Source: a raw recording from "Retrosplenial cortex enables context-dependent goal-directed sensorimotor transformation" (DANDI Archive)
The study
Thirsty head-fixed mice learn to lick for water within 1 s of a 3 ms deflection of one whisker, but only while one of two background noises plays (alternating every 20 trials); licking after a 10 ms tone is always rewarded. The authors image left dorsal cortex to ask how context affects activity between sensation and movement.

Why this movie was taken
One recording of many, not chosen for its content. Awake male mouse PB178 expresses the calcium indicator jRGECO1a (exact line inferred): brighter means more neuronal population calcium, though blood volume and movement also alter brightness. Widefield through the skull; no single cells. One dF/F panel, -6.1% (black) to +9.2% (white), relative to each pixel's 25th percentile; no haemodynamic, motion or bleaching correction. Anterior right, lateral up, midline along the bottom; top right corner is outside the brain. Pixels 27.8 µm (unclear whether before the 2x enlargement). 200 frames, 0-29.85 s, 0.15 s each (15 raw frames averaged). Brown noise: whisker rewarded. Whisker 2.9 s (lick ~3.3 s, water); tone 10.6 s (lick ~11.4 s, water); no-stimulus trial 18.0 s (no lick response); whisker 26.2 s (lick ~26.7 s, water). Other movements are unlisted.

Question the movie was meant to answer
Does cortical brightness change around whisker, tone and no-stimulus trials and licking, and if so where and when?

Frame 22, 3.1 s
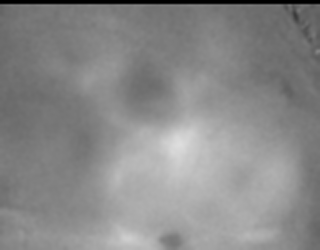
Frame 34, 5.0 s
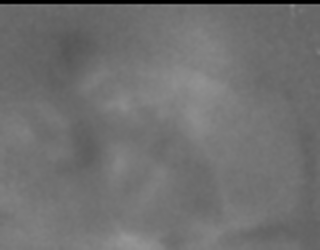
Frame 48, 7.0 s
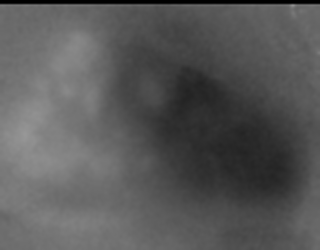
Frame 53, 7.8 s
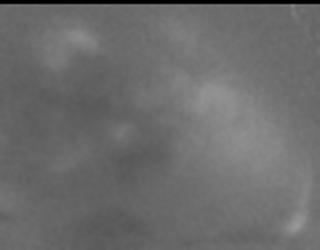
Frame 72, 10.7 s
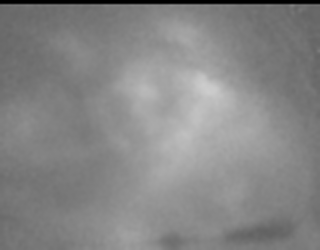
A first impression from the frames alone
The medial surge keeps a nearly fixed delay from the stimulus, not from the lick. Seen: medial cortex reaches or nears its peak about 0.4 s after the whisker (from 3.3 s), 0.3-0.5 s after the tone (10.9-11.1 s) and about 0.4 s after the second whisker (from 26.6 s). Listed first licks come at 3.3, 11.4 and 26.7 s, so the peak leads licking by about 0, 0.3-0.5 and 0.1 s. The slowest lick follows the strong tone-trial surge, which exceeds the display ceiling. Inference: the surge may be a modality-independent detection, arousal or postural reaction rather than the lick command, with reaction time set elsewhere, for example in tongue/jaw motor cortex. Brain movement in the same step and 0.15 s bins limit this to a hypothesis from three trials.

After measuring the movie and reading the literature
Cortical surge follows the cue, not spout contact
In 11 of 13 trials from three mice, cortex brightened 0.1-0.3 s after a whisker tap or tone however late the tongue then reached the water spout, but the mouse was probably already moving by then, so this is not evidence for a separate detection signal.

What cannot be tested comes first. None of the jRGECO1a clips contains a cue trial without a lick, there is no body video, and the control movie contains no licking. Whether the surge depends on movement therefore remains open.

The timing observation itself holds. In 3 of 3 hit trials of the main movie, medial cortex reached half of its rise 0.17-0.28 s after the stimulus while spout contact ranged from 0.4 to 0.8 s. Across all 13 stimulus-lick trials in five movies and three mice, half-rise fell at 0.1-0.3 s in 11. Its slope on contact time was -0.21, with a jittered bootstrap interval of -0.53 to 0.12, which excludes one-to-one tracking. One trial was late and another was already active before the stimulus. None of 5 no-stimulus, no-lick trials showed a surge. The original peak times are less secure because the surge is a plateau and partly clipped. Binning and excerpting limit precision and numbers but could not flatten a true slope of one over a 0.6 s range.

The contrast with licking is weaker than it looks. The listed lick is spout contact; the paper places jaw opening at 103 ms in rewarded whisker trials and mean contact at about 370-418 ms. The edge of the preparation moved in 12 of 13 trials, in the same bin as the surge in 7, earlier in 3 and later in 2. Outside trials, 14 of 14 edge-motion events in jRGECO1a movies preceded or accompanied a medial rise, against 0 of 6 in the tdTomato movie, which suggests that movement brings calcium activity and not just displacement. Tongue/jaw areas rise with the same timing, so the timing is not a medial speciality and does not support reaction time being set by tongue/jaw motor onset.

Several measurements go against a movement reading. Only 9 of 20 off-trial medial rises came with edge motion, and none of 4 in the main movie. A model built from edge motion outside trials underpredicted 10 of 13 trials, though it reached two thirds of the rise in 10, and it fitted PB178 poorly. The surge led the edge step on the main tone trial. The proxy may simply miss jaw and paw movement, but that is an assumption.

I give 65% to response-related activation, 22% to a movement-independent detection or arousal signal, and the rest to artefact or sensory response. Limb identity is inferred from position. Nearest opened work, PMC8285666, already links widespread hit-trial activity, limb/trunk areas included, to preparatory movement; PMC8324299 describes widespread Go-trial activity before measured movement. What is left as new is a 13-trial comparison of surge time with contact time. Unbinned frames, cue trials without movement, and jaw and paw video would decide it.

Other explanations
Detection or arousal signal that does not depend on movement: about 22%. For: underprediction in 10 of 13 trials, surge first in 2 of 12, same timing for tone and whisker. Against: 14 of 14 edge-motion events without a listed lick trial also bring a medial rise; half-rise follows the population jaw-opening time. Needs cue trials without movement.
Motion or blood artefact as the main cause: about 8%. For: no correction; edge flicker in 12 of 13 trials; slow 3% diffuse rise in tdTomato. Against: 0 of 6 tdTomato edge events gave a rise; the focal patch is absent from the one control map; paper says evoked dynamics were absent in controls. The control has no licking, so a contribution is likely and unmeasured.
Purely sensory response: about 5%. Against: similar timing for tone and whisker and rises without any listed stimulus.
Reaction time set by tongue/jaw motor onset: not supported; half-rise slope -0.15 +/- 0.13. Its maximum leans with contact (0.68 +/- 0.32, p = 0.06, uncorrected).

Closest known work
Nearest opened: PMC8285666 (passages), same laboratory, delayed whisker detection: widespread hit-trial activity including limb/trunk areas, largely correlated with preparatory movement; focal frontal activity remains in quiet trials. Differs: delayed response. Left as new here: only the single-trial comparison of surge time with contact time in an immediate-response context task, 13 trials.
PMC13313688 (opened): same dataset; movement precedes contact; late activity suggested to be movement-driven; timing against contact not tested.
PMC8324299 (opened, passages): widefield visual wheel task; widespread activity at 150-200 ms on Go but not NoGo trials, before movement at 229 ms. This supports activity preceding measured movement and so counts partly against my reading.
PMC7901152 (opened, passages): single units sorted by reaction time into stimulus-aligned and response-aligned; cites whisking about 100 ms before licking. Differs: units in S1, wMC, ALM.
PMC6859494 (not opened; abstract seen): wS1 and tongue-jaw M1 in whisker-triggered licking.

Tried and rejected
My first draft said unlisted medial surges come mostly with edge movement and cited their maps as like the stimulus maps. The systematic count does not support the first: 9 of 20. The second is weak: the six hand-picked surges had mean r 0.50-0.68 with stimulus maps, while random off-trial maps gave median 0.11 and 95th percentile 0.58, so only 4 of 6 exceed it. Some of the 20 rises are recoveries from dark dips (main movie 16.2 s). 
Peak time as timing measure: rejected (plateau, clipping). Tongue/jaw maximum 0.22 s after contact in all three main-movie trials: did not hold over 13 trials (tjS1 slope 0.59 +/- 0.39, p = 0.17).
Catch-trial lick at 19.7 s in rec_16213901 is not a lick without a surge: a medial surge peaks at 19.2 s, before the trial time of 19.5 s.
Could processing produce it? 0.15 s bins and 0.1 s event rounding blur onsets and prevent ordering of surge and movement, but contact spans 0.3-0.9 s, so they would not turn one-to-one tracking into a slope near zero; jittered bootstrap agrees. Percentile subtraction shifts levels, not times. Clipping affects peaks and slightly half-rise. Widefield averaging mixes cells and depths, so no cell-level claim is made. The clips are 30 s excerpts, so trial numbers are small.

